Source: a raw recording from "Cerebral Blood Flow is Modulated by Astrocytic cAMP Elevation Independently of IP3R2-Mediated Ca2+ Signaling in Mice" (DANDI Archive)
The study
The authors ask whether a rise in cAMP in mouse cortical astrocytes changes blood vessel diameter, and whether that needs calcium release through the IP3 receptor type 2. Most experiments use a light-driven cyclase (bPAC); startle and whisker stimulation are comparisons.

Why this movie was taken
It is one of several startle-session recordings, and was not chosen for what it shows. A male C57BL/6j mouse, 20 weeks, under ketamine-xylazine, is filmed from above over somatosensory cortex with a one-photon macroscope (560 nm excitation listed). Membrane-bound Pink Flamindo in astrocytes brightens as cAMP rises; vessels are dark and single cells are not resolved. No bPAC or blue light is listed for this file. Left: fluorescence, fixed contrast. Right: smoothed change from the first 30 s, -3% (black) to +3% (white), mid-grey none, with each pixel's slow trend removed, so slow changes may be lost. Blood volume, movement and bleaching also alter brightness; motion is not corrected. The whole recording, 0 to 370 s, is shown in 186 frames, about 2 s apart, each averaging 10 raw frames. Startle times are not stored. Scale not recorded; the view may be rotated or mirrored.

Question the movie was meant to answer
Does the astrocyte cAMP signal change during a startle session under anaesthesia, and if so when and where?

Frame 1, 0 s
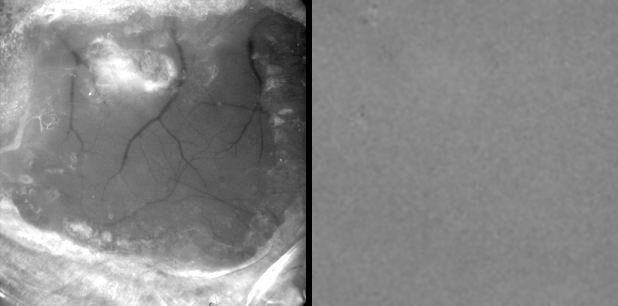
Astrocytes in this cortex are at their starting level, with no patch of raised or lowered cAMP signal. The change map is almost uniformly neutral, though this moment lies within the 30 s that define its baseline, so it cannot reveal the absolute cAMP level. Astrocytes tile the cortex and wrap its vessels with endfeet. In awake animals, arousal drives locus coeruleus neurons to release noradrenaline; alpha-1 receptors then raise astrocyte calcium, partly through IP3 receptor type 2, while beta-adrenergic receptors activate adenylyl cyclase through Gs. The cAMP arm needs longer input: in awake mice, abrupt air puffs raised astrocyte calcium without detectable cAMP, whereas foot shock gave a cAMP rise that took about 40 s to peak (PMC6981284). Pink Flamindo would report such a rise as brightening. Here xylazine, an alpha-2 agonist, probably restrains noradrenaline release further.

Branching surface vessels cross the exposed cortex, dark because haemoglobin absorbs the light, so dilation or added blood volume could dim the sensor signal without any fall in cAMP. The wide, dark trunks are probably veins; finer, paler vessels between them may be arterial. The intense patch beside one large vessel may be dense sensor expression or autofluorescent, altered tissue; its brightness alone does not mean high cAMP. The bright rim is probably bone and cement.

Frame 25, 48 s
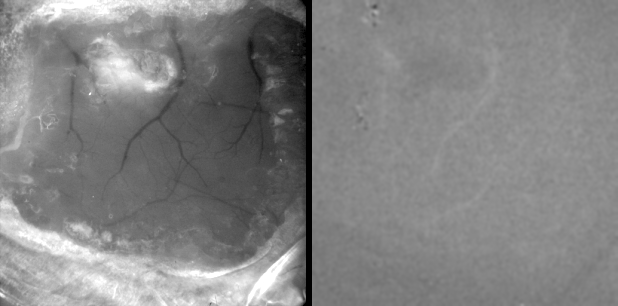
Blood is probably absorbing slightly less light over this cortex, while any astrocyte cAMP rise is weak and diffuse. From about 30 s the main vessel trunk and its large neighbours begin to brighten relative to the tissue, and a finer, paler vessel network lower in the field brightens too. The parenchyma follows, reaching 0.3 to 0.4% above baseline at 42 to 48 s without a distinct focus, and the trunk tracing is clearest at 48 s. The bone stays at or slightly below its baseline, so a brighter lamp is not the cause.

A modest fall in blood volume would unmask fluorescence in vessels and parenchyma together, though no calibre change is resolved. A cAMP rise in perivascular endfeet is possible, but the map cannot separate it from blood absorption. The intense patch stays near its baseline as the cortex rises around it, so it only looks dimmer. The bone keeps its sharpness and the cortex hardly moves, which makes focus change or movement a weaker explanation, though slight defocus of the cortex alone cannot be excluded. This gradual onset, without a known startle time, is not yet evidence of a noradrenaline-driven response.

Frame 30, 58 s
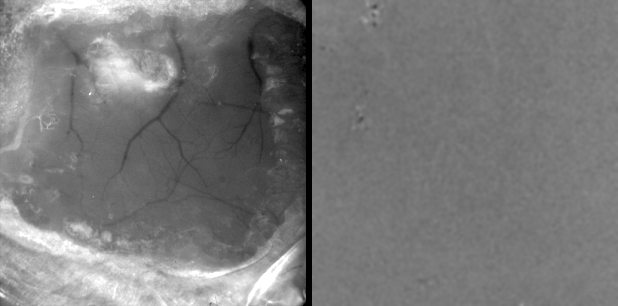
The cortical brightening disappears and the parenchyma returns to about its starting level, so the astrocytes show no sustained cAMP rise. The parenchyma loses its whole lift, about 0.35%, between 48 and 50 s. The bright tracing of the large vessels drops by about 40% in that same step, then fades more slowly and is still faintly present at 58 s. The intense patch also comes back level with the tissue around it over these seconds. By 58 s the cortex is diffusely about a quarter of a percent below baseline, too little to call a fall in cAMP.

This speed weakens the astrocyte explanation, because noradrenaline-driven cAMP signals in other work build over 30 to 40 s and last longer than a minute (PMC6981284). Blood refilling the parenchyma could restore absorption this fast, with the large vessels, probably veins, settling later, although no calibre change is visible. The bone changes by less than a tenth of a percent in that step, which argues against stray light or a lamp change.

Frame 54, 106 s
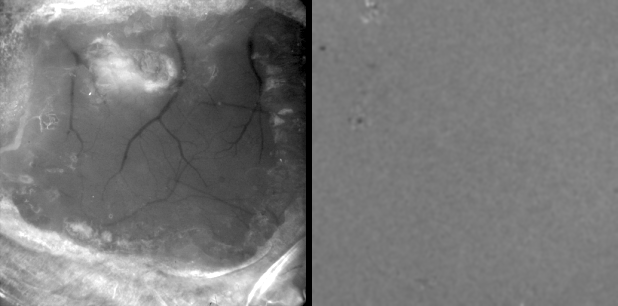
The astrocytes show no lasting cAMP change from 58 to 106 s, but the cortex dims sharply and briefly in the middle of the interval. The sensor signal falls from about 0.2% below baseline at 84 s to 0.6% below at 86 s, across the whole cortex, and has largely recovered by 90 s. A brief lift to about 0.2% above baseline follows at 98 s, and by 104 to 106 s the cortex is again slightly below neutral.

The bone dips at 86 s too, but by less than half as much, so a lamp change can explain only part of it. Blood briefly filling the parenchyma would absorb more light and could produce the rest, with the 98 s lift as the opposite swing. Either change is over within a few seconds, too fast for astrocyte cAMP to fall and be remade, or to rise and clear, across the field.

The strong vessel tracing seen at 48 s does not return, and no calibre change is resolved. If a startle fell in this interval, it produced no detectable cAMP signal. Xylazine's probable restraint of noradrenaline release could explain that, but without stimulus times this may simply be rest.

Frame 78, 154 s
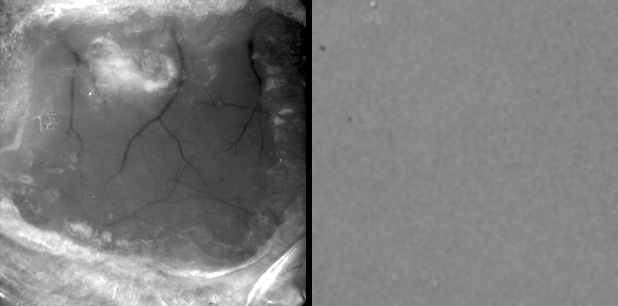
The astrocytes still show no cAMP response: from 106 to 154 s the sensor signal stays within half a percent of its starting level, with no sharp focus in the parenchyma or along the vessels. The cortex is diffusely 0.3 to 0.4% dim from 112 to 120 s, is neutral at 122 to 124 s, dims again from about 128 s to a low of 0.4% below baseline at 136 s, then returns to within about 0.2% of neutral from 140 to 154 s. This recovery is not a rise in cAMP.

The bone shares these swings only in part, so unsteady illumination cannot account for all of them. Dimming that returns within seconds probably reflects slow fluctuations in blood volume: in other work on anaesthetised mice, cortical arteries oscillate at 0.06 to 0.2 Hz (PMC12285523). A shared neuromodulatory input could also act this broadly, but astrocyte cAMP would be expected to change more slowly. The vessels keep their calibre as far as can be resolved.

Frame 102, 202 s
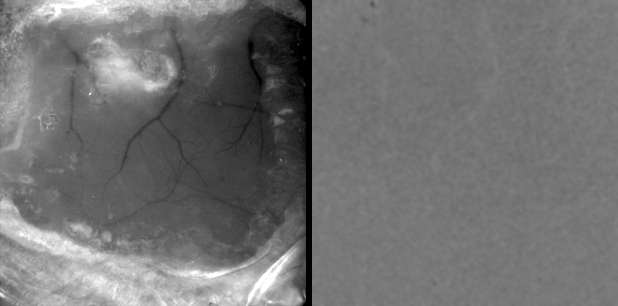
The cortex now brightens in short, repeated lifts, but the astrocytes hold no cAMP rise. The sensor signal reaches about 0.6% above baseline at 156 s, 0.5% at 176 s and 0.6% at 188 s, each without a focus, and the sharpest is lost within 2 s. It ends about a quarter of a percent below baseline at 202 s. In other work, noradrenaline-driven astrocyte cAMP takes tens of seconds to build and clears slowly (PMC6981284), so these lifts are too brief.

The bone rises by well under half as much at the 176 and 188 s lifts, so changing illumination explains only part of them; at 192 to 194 s cortex and bone rise together, as a lamp change would make them. A brief fall in blood volume would unmask fluorescence in the parenchyma. The large vessels, probably veins, do not brighten more than the tissue at 188 s but do so about 4 to 6 s after the sharper lifts, at 180 to 182 s and again at 192 s. A delay between parenchyma and veins fits blood moving through the tissue better than endfoot cAMP. The trunk is faintly brighter than its surroundings again at 202 s. No calibre change is resolved and the cortex hardly moves.

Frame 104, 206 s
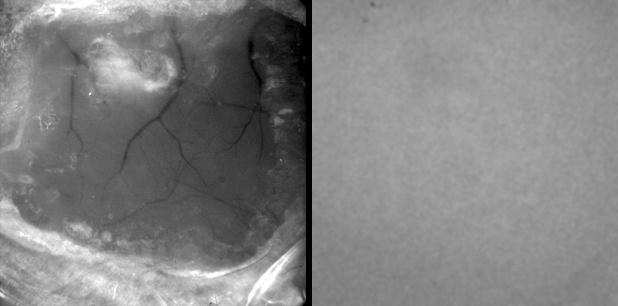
The sensor signal brightens across the whole cortex again, slightly more than at 156 and 188 s, but this is not evidence that astrocyte cAMP has risen. It climbs from about a quarter of a percent below baseline at 202 s to 0.7% above at 206 s, with no spreading front.

A brain-wide noradrenaline surge could act this broadly, and a startle may have just occurred, although in other work astrocyte cAMP builds over tens of seconds (PMC6981284). Less blood in the tissue would also unmask fluorescence. The vascular pattern favours this: the finer, paler vessels brighten slightly more than the parenchyma, while the large dark ones, probably veins, rise less than their surroundings over these 4 s. Vessel calibre does not visibly change.

The bone rises by only about a third as much as the cortex. In companion recordings, step changes in light move bone and cortex about equally, so a lamp change or scattered light probably contributes only part here. The intense patch lags slightly, as expected if it is partly autofluorescent or less perfused. If the signal lasts tens of seconds in cortex while bone returns to baseline, cAMP becomes more likely.

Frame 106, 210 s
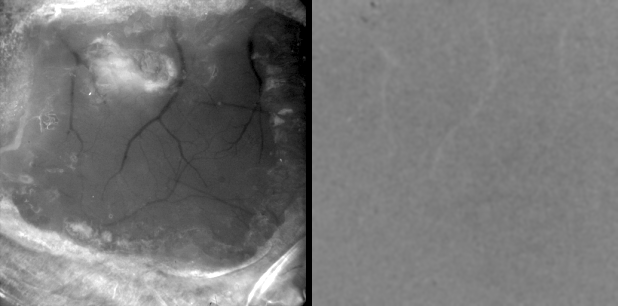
The astrocytes do not sustain the brightening seen at 206 s, so it was almost certainly not a cAMP rise. More than half of the signal is lost across the cortex by 208 s, and the parenchyma is at baseline by 210 s. Astrocyte cAMP would clear over many seconds. The bone does not follow the same course: it is still rising slightly at 208 s while the cortex falls, so one shared light change does not explain the event.

As the cortex settles, the main trunk and the large vessels on either side of it become brighter than the surrounding tissue, clearest at 210 s, about 4 s after the cortical peak. A similar delay followed the earlier lifts. Parenchymal blood volume that falls and refills first, with the large veins changing seconds later, would give this order; a change in venous oxygenation could add to it. No calibre change is resolved. Endfoot cAMP around the same vessels is possible but would not be expected to come and go this fast. The intense patch no longer stands out, and the cortex shows almost no displacement, so haze or movement is a weaker explanation.

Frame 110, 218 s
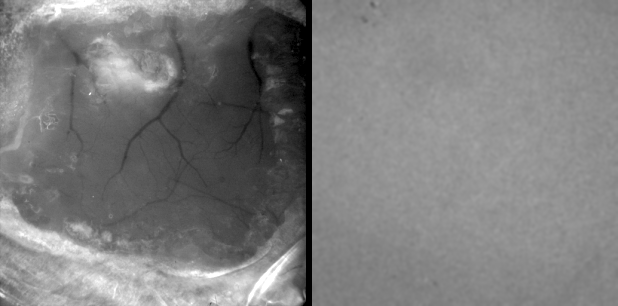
The sensor signal brightens across the whole cortex once more, but it is too early to call this a cAMP rise in the astrocytes. The cortex first slips slightly below baseline at 212 to 214 s, then climbs to just above neutral at 216 s and about 0.5% above baseline at 218 s, with no focus or spreading front. The surrounding bone rises only about a third as much and the intense patch lags. This is the pattern seen at 206 s, so the same cause is likely: mainly a brief fall in parenchymal blood volume, with some shared illumination. This climb takes about 4 s, which leaves room for a noradrenaline-driven cAMP rise only if it lasts.

The brightening along the trunk and neighbouring large vessels is weaker by 212 s and gone by 216 s, as the cortex rises again. It therefore outlasted the cortical lift by several seconds and then faded, which argues against sustained vasoconstriction or an endfoot cAMP response and fits blood passing through the veins after the parenchyma has changed.

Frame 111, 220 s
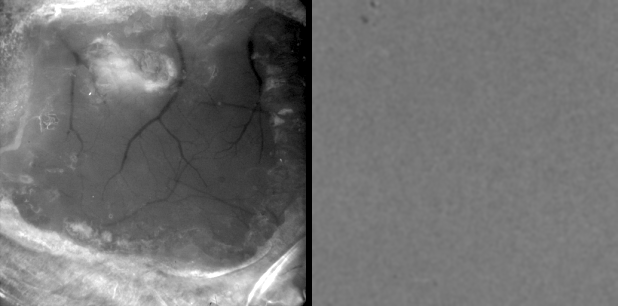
The astrocytes lose this brightening within about 2 s, so it fails the persistence test and was almost certainly not a cAMP rise. The sensor signal drops from about 0.5% above baseline at 218 s to nearly 0.2% below at 220 s, everywhere at once, with no focus left behind. Clearing cAMP through phosphodiesterases usually takes many seconds in other work, and it would be unlikely to finish across the whole cortex in one step.

The surrounding bone falls by only about a third as much, and the lag of the intense patch shrinks. A shared change in illumination or light scattered from the cortex can explain the bone's part; blood rapidly returning to the parenchyma best explains the larger cortical part. The large vessels show no calibre change and no separate brightening yet. Lifts now recur at uneven intervals of roughly 10 to 20 s, which could follow stimuli, breathing or spontaneous fluctuations in vessel tone; none shows that startle reached the astrocytes.

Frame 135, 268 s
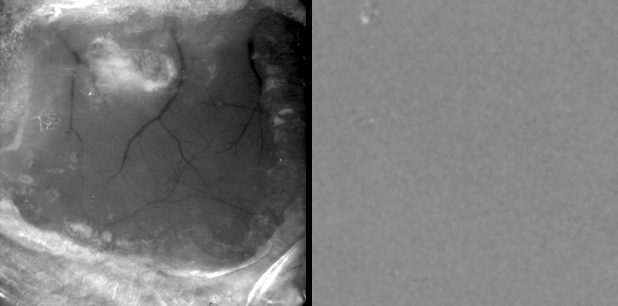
The astrocytes still show no convincing cAMP response. Just after the last lift, at 222 s, the main trunk and a neighbouring large vessel brighten relative to the tissue, again about 4 s behind the parenchyma, and the tracing fades within several seconds. The same delay as after 206 s strengthens the reading of a blood-volume change passing from parenchyma to veins.

Another brief lift reaches 0.3% above baseline at 236 s with almost none in the bone, and is lost by 238 s. The cortex is about a quarter of a percent below baseline at 240 s while the trunk is faintly brighter, so the order repeats weakly. No constriction is resolved.

From 244 s the cortex holds 0.1 to 0.3% above baseline until 264 s and dips to neutral at 266 s. The bone, which has no astrocytes, rises at least as much over these 20 s. Drifting illumination therefore explains this small plateau better than a weak, widespread cAMP rise. The cortex hardly moves in this interval.

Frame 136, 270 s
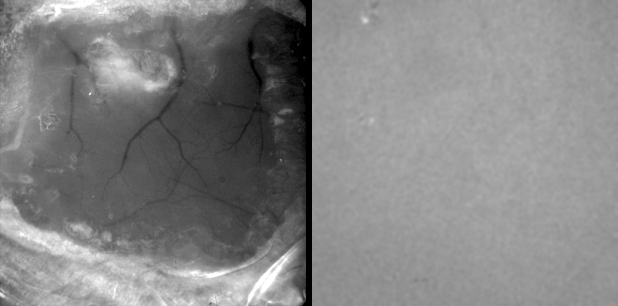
The sensor signal brightens sharply across the whole cortex again, without convincing evidence of an astrocyte cAMP rise. It steps from about 0.2% above baseline at 268 s to 0.8% at 270 s, the highest level so far, within one 2 s interval and with no focus or spreading front. The bone, which has no astrocytes, was already slightly raised and gains less than a third as much in this step, and the intense patch lags slightly, as at 206 and 218 s.

Illumination or scattered light can account for the part shared with bone. Lower parenchymal blood volume best explains the rest: the finer, paler vessels brighten a little more than the parenchyma and the large dark vessels a little less, the same pattern as at 206 s, though no calibre change is resolved. A startle-driven noradrenaline surge could act this broadly, but astrocyte cAMP would be expected to build more slowly and would leave the vessels' relative brightness unchanged. This step starts from an already slightly raised level, so what remains after any rapid drop will matter more than its peak.

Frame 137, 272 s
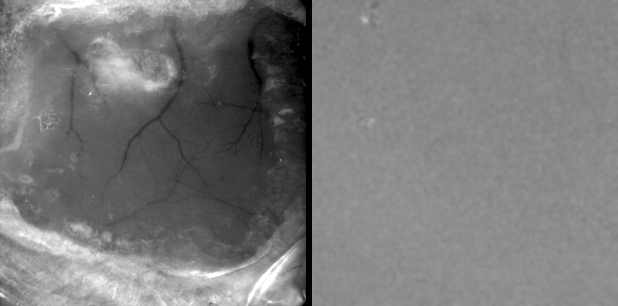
The astrocytes do not hold this brightening either, so the step at 270 s was very probably not a cAMP rise. The sensor signal falls from 0.8% to about 0.3% above baseline within 2 s, across the whole cortex with no focus left behind. The bone falls by only about a fifth as much. Astrocyte cAMP would be expected to clear more slowly, and a change in light alone should have moved bone and cortex together, so blood returning to the parenchyma fits best. What remains is close to the small offset present at 268 s and no greater than the bone's, so this event adds nothing lasting to it.

The large vessel nearest one margin and one branch of the main trunk are still very faintly darker than the surrounding tissue, opposite to the 48 s pattern. The large vessels also lagged the parenchyma during earlier lifts, so they probably hold or receive slightly more blood, or less oxygenated blood, at this moment. No dilation is resolved, and only persistence would support a lasting vascular response.

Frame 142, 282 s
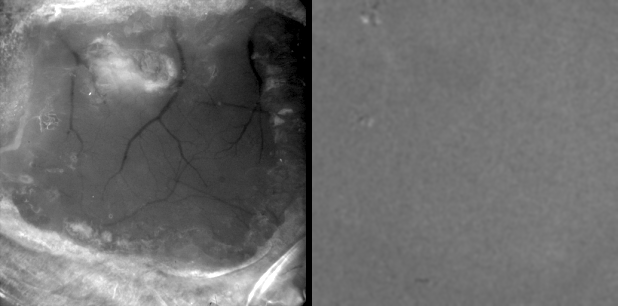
The astrocytes lose the small signal offset present since about 244 s, and its loss shows that it was not a cAMP rise. The sensor signal is about 0.3% above baseline at 274 s, then falls across the whole cortex, fastest by 276 s and more gradually to about a quarter of a percent below baseline at 282 s, without a focus or front.

This takes about 8 s, slower than the earlier flashes, so clearance by phosphodiesterases is conceivable on timing alone. The bone, however, falls further, by about 0.7% against 0.5% in the cortex, and it has no astrocytes. Declining illumination therefore explains the fall. In companion recordings, similar steps also move bone and cortex together.

The faint vessel darkening at 272 s does not last: the trunk is slightly brighter than its surroundings at 274 s, about 4 s after the last lift, repeating the earlier delay between parenchyma and large vessels and arguing against sustained dilation. The intense patch dims a little more than the cortex around 278 s; vessel calibre does not visibly change.

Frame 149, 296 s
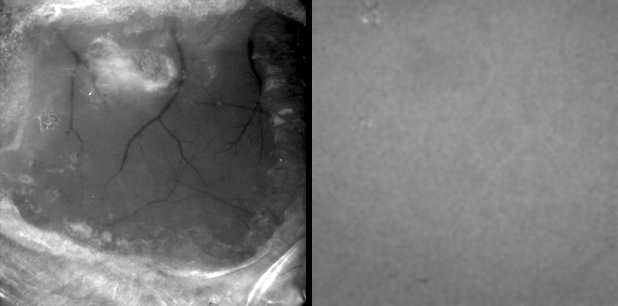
The sensor signal brightens across the whole cortex again, but only in the last 2 s, so this is not yet evidence of a cAMP rise in the astrocytes. From 282 to 294 s it wavers between about neutral and half a percent below baseline, with no sustained response, while the bone stays steadily low. It then steps to about 0.4% above baseline at 296 s, with no focus or spreading front.

The bone rises by less than a third as much and remains below its own baseline, so extra illumination or scattered light can explain only a small part. The intense patch lags and the large dark vessels rise slightly less than the tissue around them, as at 206 and 218 s. A brief fall in parenchymal blood volume fits this pattern best, though vessel calibre does not visibly change. A startle-driven noradrenaline surge remains possible, but astrocyte cAMP should then outlast the next few frames.

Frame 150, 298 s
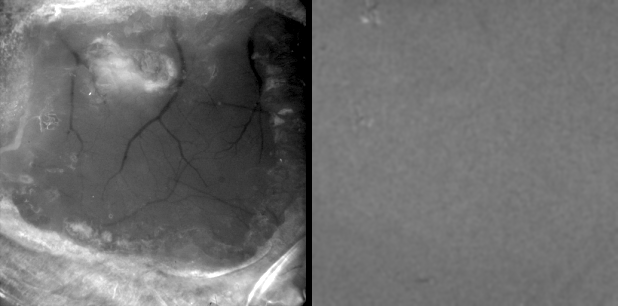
The astrocytes lose this brightening within about 2 s, so it fails the persistence test and was very probably not a cAMP rise. The sensor signal falls from about 0.4% above baseline at 296 s to slightly below it at 298 s, across the whole cortex, with no focus left in the parenchyma or along the vessels. The bone falls by only a quarter as much, and the lag of the intense patch shrinks.

Phosphodiesterases would be unlikely to clear astrocyte cAMP everywhere in one step. Blood quickly refilling the parenchyma best explains the larger cortical drop; a small change in illumination or scattered light can explain the bone's part. Vessel calibre does not visibly change, so a lasting constriction gains no support, and no endfoot signal stands out. These short lifts have recurred at uneven intervals since 156 s. They could be spontaneous fluctuations in vessel tone, follow breathing or follow startles, but none shows startle reaching the astrocytes' cAMP.

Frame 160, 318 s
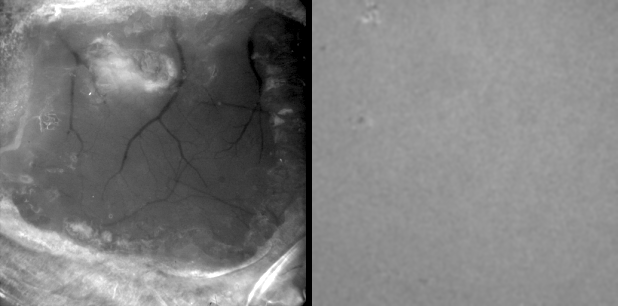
The sensor signal rises across the whole cortex again, this time over about 10 s, but most of the rise is probably light rather than astrocyte cAMP. After 298 s the signal dips to nearly half a percent below baseline at 300 to 302 s and is still about 0.35% below at 308 s. It is just above neutral by 312 s, 0.25% above at 316 s, and then jumps to nearly 0.6% at 318 s, with no focus or spreading front.

A gradual, brain-wide noradrenaline effect could look like this. However, the bone rises by the same 0.6% between 308 and 316 s, so brightening illumination explains that part. Only the last step is larger in cortex than in bone, by nearly threefold, which is the pattern of the earlier short lifts and fits a brief fall in parenchymal blood volume.

The main trunk is brighter than its surroundings at 300 to 302 s, some 4 to 6 s after the 296 s lift, and fades as this rise proceeds. That repeats the order of parenchyma first and large vessels later. No constriction is resolved. Persistence above the bone's level would favour cAMP.

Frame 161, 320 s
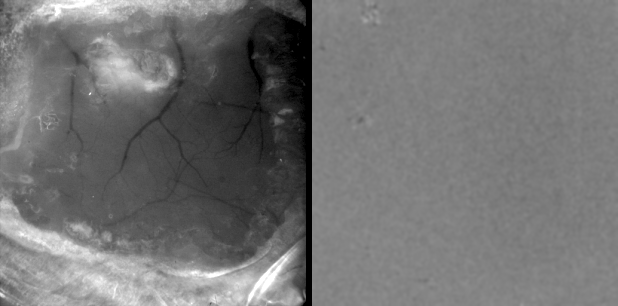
The astrocytes do not sustain the brightening that peaked at 318 s, so a cAMP rise is very unlikely. The sensor signal falls within 2 s from nearly 0.6% above baseline to about neutral, across the whole cortex, with no focus left in the parenchyma or along the vessels. Phosphodiesterases would be unlikely to clear cAMP this fast and this evenly.

The bone falls by less than a third as much, so the central cortex is now slightly dimmer than the bone relative to baseline: the test of persistence above bone has failed. A drop in illumination or scattered light can explain only the part shared with bone. Blood refilling the parenchyma best explains the rest, as after the earlier lifts, although bone also differs optically from cortex. The large vessels show no tracing yet and vessel calibre does not visibly change, so neither constriction nor an endfoot response gains support.

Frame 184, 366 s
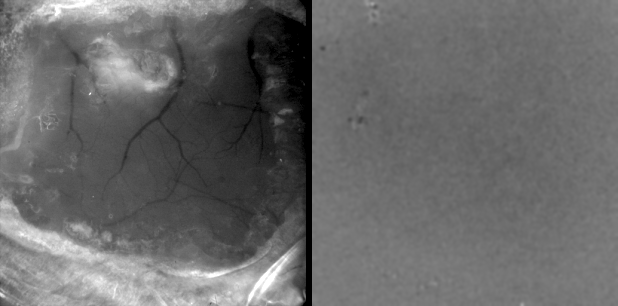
The astrocytes show no lasting cAMP rise between 320 and 366 s, while brief cortical lifts and dips continue. The sensor signal falls to about 0.35% below baseline at 332 to 334 s, lifts to nearly 0.4% above at 340 s and 0.3% above at 346 s, each lost within 2 s, and then wavers slightly below baseline. It drops in one step from near neutral at 364 s to about half a percent below at 366 s, without a sharp focus.

The bone shows less than half of each lift and about a third of the final drop, so changing illumination alone does not fit. Less blood in the parenchyma during the lifts, and more during the dip, would explain the larger cortical changes. A fall in astrocyte cAMP at 366 s is unlikely, because it would have to happen across the whole field within 2 s.

The large vessels are faintly brighter than their surroundings at 342 to 344 s, just after the first lift, and at 350 s, about 4 s after the second, which repeats the earlier delay. No calibre change is resolved. So far no startle-evoked astrocyte cAMP response is identifiable under this anaesthesia, though unknown stimulus times prevent calling that a failure to respond.

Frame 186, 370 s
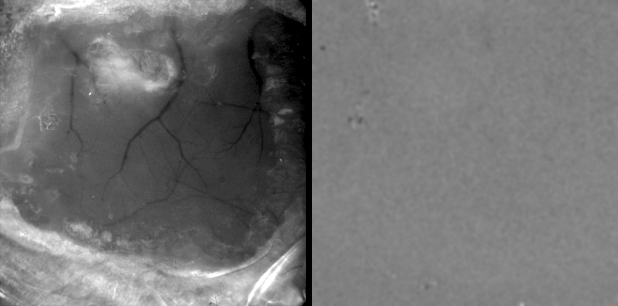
The astrocytes end the recording with the sensor signal back at about its starting level, so the dimming at 366 s was almost certainly not a fall in cAMP. The cortex recovers from about half a percent below baseline to 0.2% below it at 368 s and about neutral at 370 s. The central cortex rises more than twice as much as the surrounding bone, leaving the map nearly even, with no focus or front. Resynthesis of cAMP across the whole field in 4 s is unlikely. Blood draining from the parenchyma would explain the larger cortical change, probably with some drift in illumination. The vessels show no clear tracing or calibre change.

Over the whole session, the movie shows no identifiable, sustained astrocyte cAMP rise. That fits xylazine restraining noradrenaline release, but does not demonstrate it: even in awake mice, brief air puffs gave no detectable astrocyte cAMP signal in other work (PMC6981284). Stimulus times are unknown, slow changes may have been removed, and small or local cAMP changes could be hidden beneath these fluctuations.

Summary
Astrocytes tile the cortex and wrap its vessels. Noradrenaline raises their cAMP through beta-adrenergic receptors, and Pink Flamindo would report this as brightening, but blood also dims the sensor. In awake mice, abrupt air puffs gave no detectable astrocyte cAMP, while foot shock gave a rise peaking after about 40 s (PMC6981284). Here the cortex stayed within about 1% of its detrended baseline. It brightened 0.3 to 0.4% at 42 to 48 s, with the vessels traced, while bone did not. It dimmed 0.6% at 86 s. From 156 s, brief lifts recurred at uneven intervals (including 156, 176, 188, 206, 218, 270, 296, 318 and 340 s), most lost within 2 to 4 s. Bone, which has no astrocytes, showed on average about a third of each lift, and the large dark vessels, probably veins, brightened relative to tissue about 4 to 6 s later. Brief falls in blood volume explain this best, with some shared light. Slower changes, 244 to 264 s, 274 to 282 s and 308 to 316 s, were matched by bone and are probably illumination. No calibre change was resolved. Xylazine probably restrained noradrenaline release, though the movie does not show this.

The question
Probably not, as far as this movie can tell. I saw no identifiable, sustained astrocyte cAMP change at any time or place. The lifts, for example at 206, 218, 270 and 296 s, were lost too fast to be cAMP, and the climb to 318 s was mostly matched by bone and gone by 320 s. A cortex-wide rise of about 2% in raw brightness, lasting a minute or two, should have survived trend removal and stood clear of the fluctuations; one below about 1% might not. The movie cannot show that startle failed to act: stimulus times are unknown, and weak, very slow or local signals could be hidden. Brief startle may not raise astrocyte cAMP measurably even without anaesthesia.

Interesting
1. The parenchyma brightened first and the large dark vessels 4 to 6 s later (206 then 210 s; 218 then 222 s; 296 then 300 s), while finer, paler vessels rose slightly more than tissue during the lifts. This suggests blood-volume changes passing from the arterial side and parenchyma to veins. Confidence is moderate: calibre is unresolved, and slight axial movement or venous oxygenation could contribute. Two-photon diameter measurements with a cAMP-insensitive sensor and two-wavelength reflectance would test it.

2. The lifts became frequent only after about 150 s. They may be spontaneous vascular oscillations, which occur at 0.06 to 0.2 Hz in cortical arteries of anaesthetised mice (PMC12285523), or follow breaths or startles. Confidence in any one trigger is low. Logging stimuli, breathing and lamp output would separate them.

3. Vessels and parenchyma brightened together from about 30 to 48 s while bone stayed flat, the slowest cortex-specific rise here. Lower blood volume is likeliest; endfoot cAMP or slight defocus of the cortex is possible. Confidence in cAMP is low. A cAMP-insensitive sensor in the same mouse would test it. The raw decline over the session, by contrast, is nearly equal in cortex and bone (about 10%), so it gives no sign of a slow cAMP fall.

